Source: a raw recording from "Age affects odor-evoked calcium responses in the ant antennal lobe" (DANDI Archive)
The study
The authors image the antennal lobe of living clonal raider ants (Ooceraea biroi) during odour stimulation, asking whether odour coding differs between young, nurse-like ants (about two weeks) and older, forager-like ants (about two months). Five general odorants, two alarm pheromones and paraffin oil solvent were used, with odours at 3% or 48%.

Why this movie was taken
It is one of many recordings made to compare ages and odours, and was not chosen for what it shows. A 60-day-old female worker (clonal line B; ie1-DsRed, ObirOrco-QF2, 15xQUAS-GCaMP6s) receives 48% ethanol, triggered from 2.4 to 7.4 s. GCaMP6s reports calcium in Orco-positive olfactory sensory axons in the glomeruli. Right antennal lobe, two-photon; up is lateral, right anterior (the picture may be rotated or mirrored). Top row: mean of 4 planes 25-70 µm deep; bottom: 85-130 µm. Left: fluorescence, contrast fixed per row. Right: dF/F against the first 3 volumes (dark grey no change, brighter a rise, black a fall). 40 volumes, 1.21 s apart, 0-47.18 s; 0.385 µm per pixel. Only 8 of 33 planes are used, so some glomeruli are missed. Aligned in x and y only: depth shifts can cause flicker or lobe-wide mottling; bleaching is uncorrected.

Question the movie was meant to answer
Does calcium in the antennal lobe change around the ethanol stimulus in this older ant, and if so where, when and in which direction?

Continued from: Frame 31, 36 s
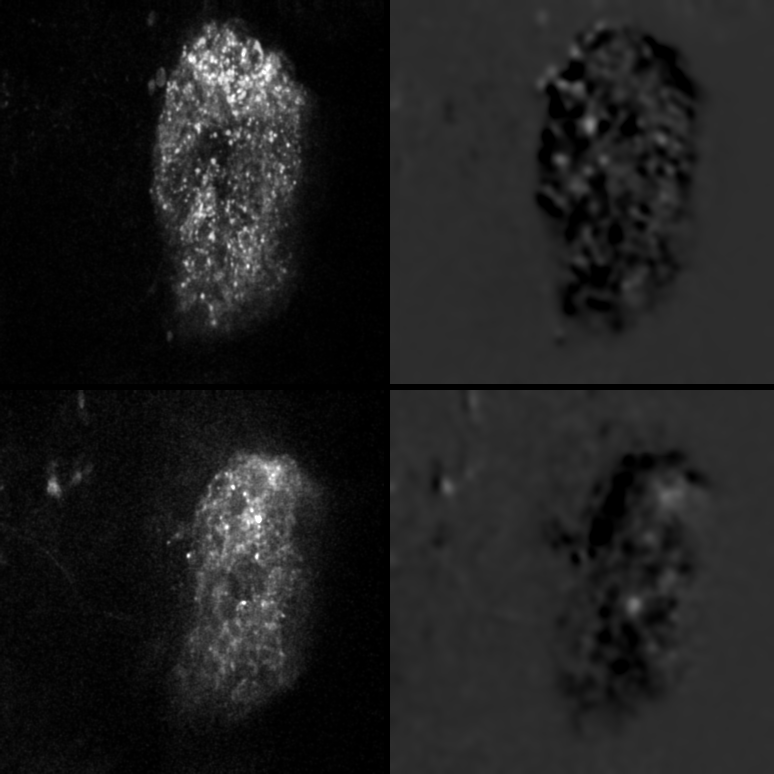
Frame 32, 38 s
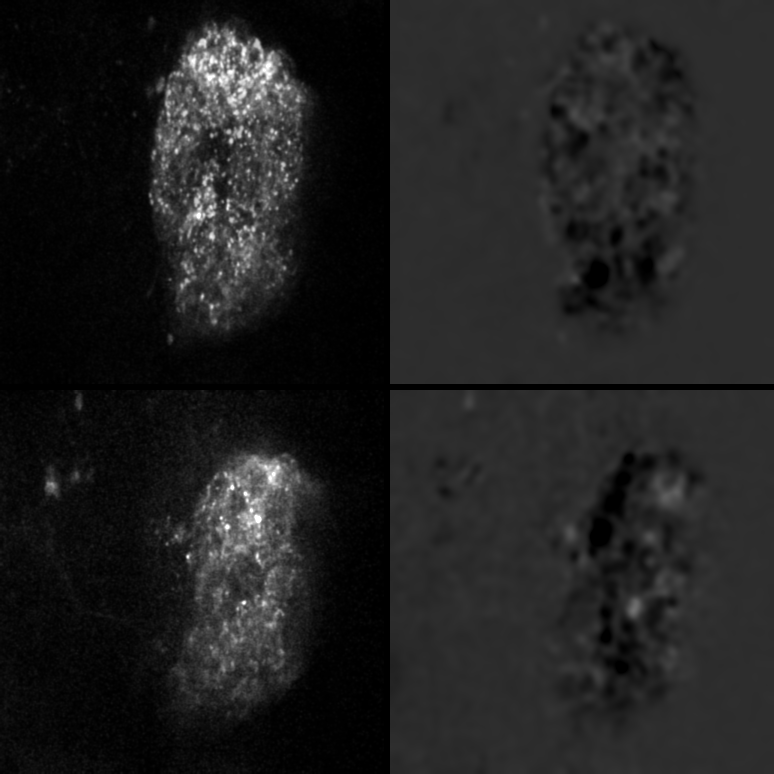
The superficial olfactory axons have settled back near resting calcium, with no sign of renewed ethanol drive. Their mosaic of dark holes and bright specks collapses within one volume as the puncta realign, and the specks near the former ethanol-driven inputs go with it, so those were displaced tissue rather than activity. The ring-like profile at the lateral-anterior end is no longer clear either, which supports its having come from another depth.

The two medial dips return once more, the more posterior one compact and rounded. Repeated loss during movement and return on settling suggests a local feature of this tissue: a lasting depth offset, bleaching or sustained suppression of one input. Nothing ties it to ethanol.

The deep axons have not realigned as well. Their posterior-lateral loss sharpens opposite a lateral-anterior gain, a pairing that fits residual displacement, perhaps a slight tilt. The mid-lobe spot persists over bright puncta, so modest late activity there remains unresolved.

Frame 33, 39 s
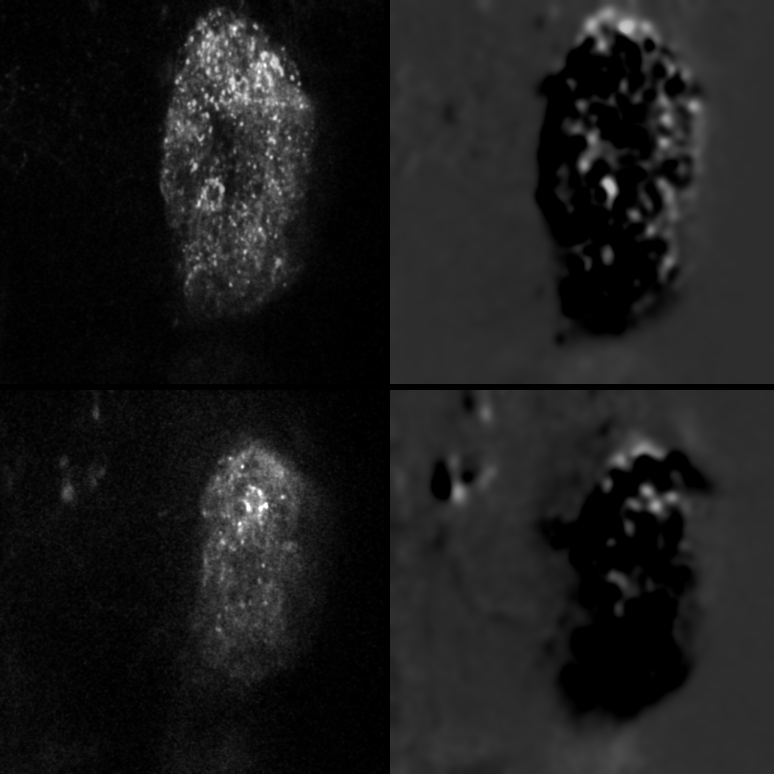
The antennal lobe has been carried out of position again, so the near-total loss in dF/F says nothing reliable about calcium in the olfactory axons. Within one volume the lobe's outline shifts anteriorly and laterally in both layers and its medial end retreats, leaving loss along the vacated posterior side and a gain at the lateral tip. The structure outside the deep lobe also moves anteriorly, becoming dark-bright pairs, which broad inhibition could not do. The deep cross-section also narrows and dims medially, so a depth change or tilt probably accompanies the sideways shift.

A ring of puncta appears in the superficial mid-lobe, and a bright cluster in the lateral deep lobe resembles the one at 35 s. These are probably axons from other depths, not newly active inputs, and the bright speck at the ring is no evidence of renewed ethanol drive.

This repeats the 34-35 s displacement after only about 4 s, perhaps through body-muscle or gut contractions. The late mid-lobe signal in the deep axons can't be assessed here.

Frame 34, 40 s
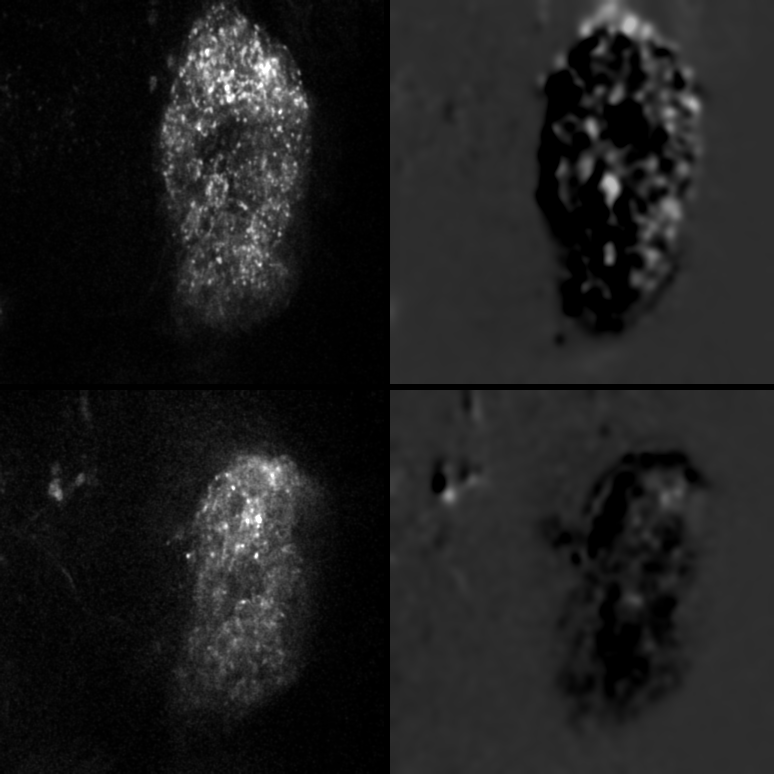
The deep olfactory axons were not silenced at 39 s: much of their signal returns within one volume as the lobe regains its width and medial end. Loss shrinks to a dark posterior-lateral strip and a patchy medial core, opposite a lateral-anterior gain much as at 38 s. The structure outside remains a dark-bright pair, so these patterns fit residual displacement better than lingering inhibition. A faint mid-lobe spot reappears, but late activity there remains unresolved.

The superficial axons are still out of register, with posterior loss and gain at the lateral tip and along the anterior side. Their bright mid-lobe speck stays with the cluster that formed the ring, so it is probably displaced axons, not renewed ethanol drive.

The deep layer was disturbed first at 34 s and now recovers first. If deep planes are scanned later in each volume, movement during the scan explains both, without layer-specific inhibition.

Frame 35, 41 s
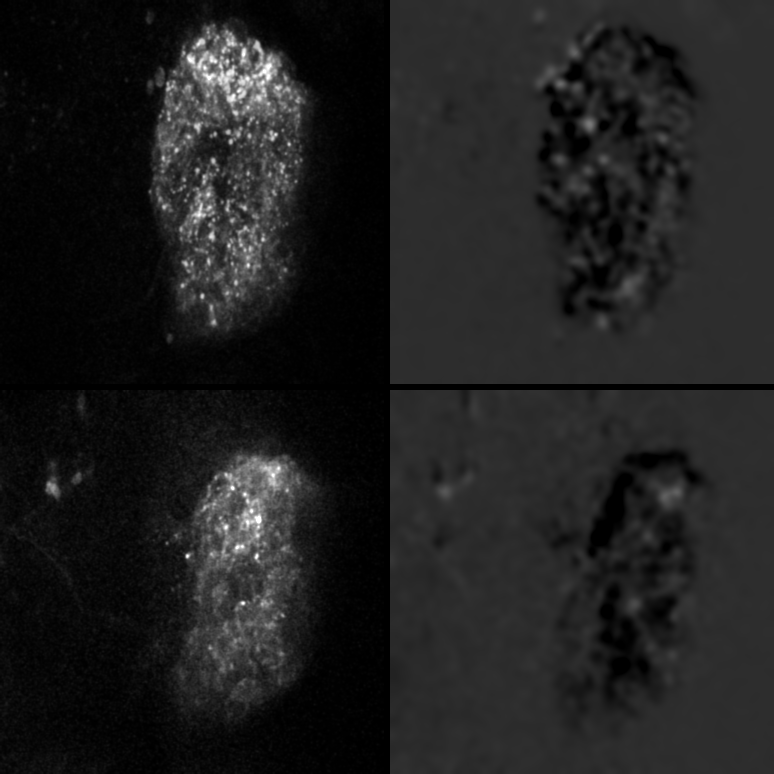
The superficial olfactory axons were not silenced at 39-40 s: their signal returns within one volume as the lobe moves back posteriorly and regains its medial end. The broad posterior loss and the anterior and lateral-tip gains collapse together, and the bright mid-lobe speck vanishes with its cluster of puncta, so that speck was displaced tissue rather than activity. A mosaic of dark holes remains, and a ring-like profile is visible again at the lateral-anterior end, much as at 36 s, so the depth is probably still offset. The few bright specks in the posterior-lateral lobe are too scattered to suggest renewed ethanol drive.

The deep axons change little. Their posterior-lateral loss and lateral-anterior gain persist while the structure outside realigns partly, which suggests a residual tilt or depth offset more than a simple sideways shift. Their medial core stays dark, and the mid-lobe spot is faint and unresolved. The superficial layer recovering one volume after the deep one again fits movement during the scan.

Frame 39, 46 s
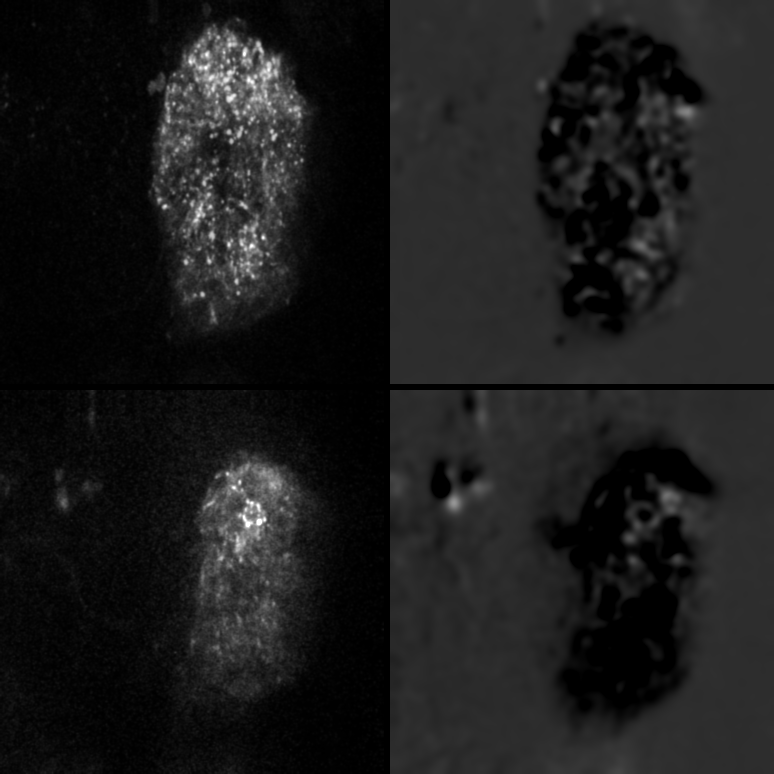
The olfactory axons stay near or slightly below resting calcium during a quiet spell at 42-45 s, then the brain moves again. In the superficial planes the mosaic clears by 42 s, leaving the posterior-medial dip and a small, faint spot near the former ethanol-driven inputs that does not grow, so renewed drive is unlikely. The deep posterior-lateral loss and lateral-anterior gain soften slightly but persist, as does the faint mid-lobe spot, which suggests a lasting depth offset or tilt.

At 46 s, within one volume, nearly all deep axons appear to lose signal, but this is probably not silencing. Their puncta are replaced by a ring resembling the one at 34 s, the medial end dims and narrows, and the structure outside shifts into dark-bright pairs. The superficial outline barely moves while its mosaic returns. This deep-first pattern again fits movement beginning during the scan, though unequal displacement by depth remains possible. Nothing here adds to the early, local superficial rises as a credible response of the lobe to ethanol.

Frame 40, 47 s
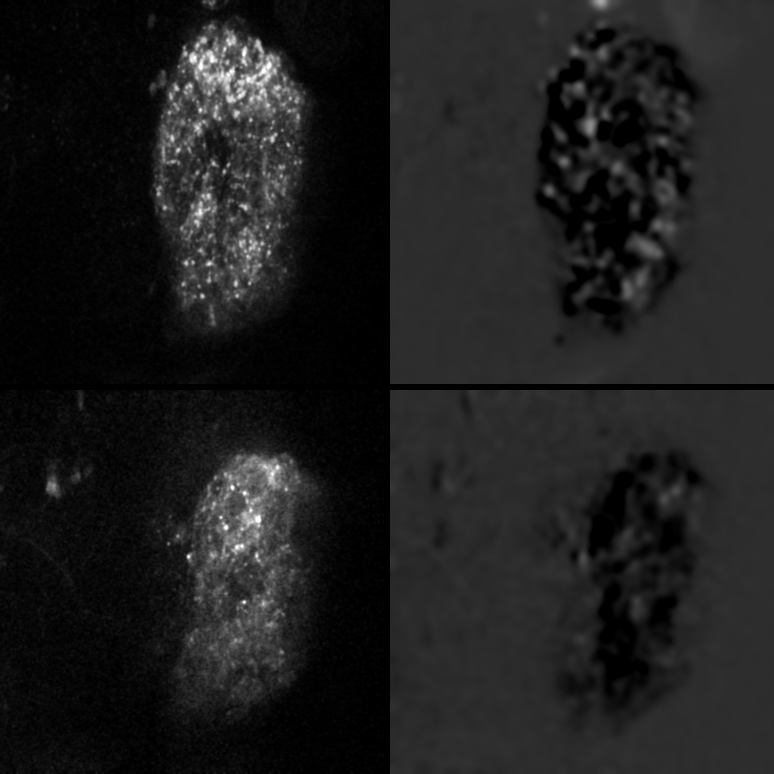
The deep olfactory axons were not silenced at 46 s. Much of their signal returns within one volume as the lobe widens again medially, the ring gives way to scattered puncta and the structure outside nearly realigns. A dark posterior-lateral strip, a medial core and a weak lateral-anterior gain remain, much as at 40 s, so the depth is probably still offset and late mid-lobe activity stays unresolved.

The superficial mosaic meanwhile becomes denser and extends laterally. The outline hardly moves, but puncta rearrange and a bright structure appears just beyond the lateral tip, which points to a depth change. Disturbance again reaches the superficial layer as the deep one recovers, supporting movement during the scan over inhibition.

The recording ends here with ethanol linked credibly to calcium rises in a few superficial inputs: two strong posterior-lateral ones starting near 5 s, the inner fading by about 27 s, and weaker, briefer ones at the lateral end and along the medial posterior edge. Fibres behind the lobe also brightened early, for an uncertain reason. The early dip remains ambiguous, and inputs in unsampled planes could have been missed.

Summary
Olfactory sensory axons bring odour information from the antenna into the antennal lobe. In insects generally, axons sharing a receptor converge on one glomerulus, where spike-driven calcium entry releases transmitter; GCaMP6s reports that calcium. The axons were near rest at 0 s. After the 2.4 s ethanol trigger, two adjoining superficial patches at the posterior edge of the lateral half rose from 5 s and held about 45-50% through 8-10 s. The outer one then fell to under 20% by 13-15 s, while the inner was still about a third above baseline at 15 s and merged into background by about 27 s. Weaker rises at the lateral end and along the medial posterior edge were over by about 11 s. Fine fibres behind the lobe brightened in place from about 4 s and faded by about 17 s. A compact dip between the strong patches appeared by about 5-6 s and was gone by 11 s. The deep axons showed no convincing ethanol response. Abrupt losses at 12, 30, 34-35, 39-40 and 46-47 s came with rearranged puncta, shifted outlines or displaced outside structures, and largely reversed within a volume or two. The brain probably moved, so these were not widespread silencing. The last volume was still disturbed.

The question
Yes for the direction, place and onset of the main response, only partly for the rest. Calcium rose in a few superficial inputs after ethanol began, most strongly in two posterior-lateral ones. The rise was visible at 5-6 s, strongest through about 10 s, and nearly gone by 27 s; its exact duration is uncertain because depth shifted from about 10 s. A second ethanol recording from this ant (rec_16046803) shows rises in the same posterior-lateral area, again from 5 s to above 40%, with the weaker lateral and medial rises, so these are repeatable. The alarm pheromone 4-methyl-3-heptanol in the same ant (rec_16046605) instead most strongly drove a deep anterior input, with a weaker rise near the inner patch and none in the outer, so the pattern depends on the odour. Another 60-day-old ant (rec_16043173) also responded superficially toward its lateral, posterior side. The large losses at 34 and 39 s, and the mosaic at 47 s, do not answer the question; similar displacements occur in this ant's other two recordings. No solvent trial was compared, these few recordings cannot establish an age effect, and unsampled planes may hold other responses.

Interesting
1. A dip lay between two excited inputs and recovered before them. It could reflect presynaptic inhibition by local interneurons, known on fly sensory terminals (PMC4994068, PMC6416470), or direct suppression of a receptor neuron. Confidence is low, since it was only slight and brief in the second ethanol trial. Repeated ethanol and solvent trials with a calcium-insensitive reference label, then GABA-receptor block, would test this.

2. The inner input stayed raised well past the trigger and outlasted its neighbour. Lingering ethanol, prolonged firing or slow calcium clearance could cause this; in flies, too, some sensory axons keep raised calcium after an odour ends (PMC5960692). Confidence is high that the signal outlasted the trigger, but low about cause and full duration. Measuring odour at the antenna with a photoionization detector while recording sensory spikes would separate these.

3. Fine labelled fibres behind the lobe brightened in both ethanol trials and, more weakly, in the alarm-pheromone trial. They may be other labelled neurites responding to odour or to air flow. Confidence is moderate that the signal follows the stimulus, low about identity. Solvent and air-only trials, and tracing the fibres, would test this.

4. Displacement exposed ring-like arrangements of puncta, in the deep lobe at 34 s and the superficial mid-lobe at 39 s. Axons may wrap an unlabelled core, such as a glomerular centre, trachea or glial process. Confidence is moderate that the rings are structural, low about their identity. High-resolution stacks with synaptic, glial and tracheal labels would identify the core.

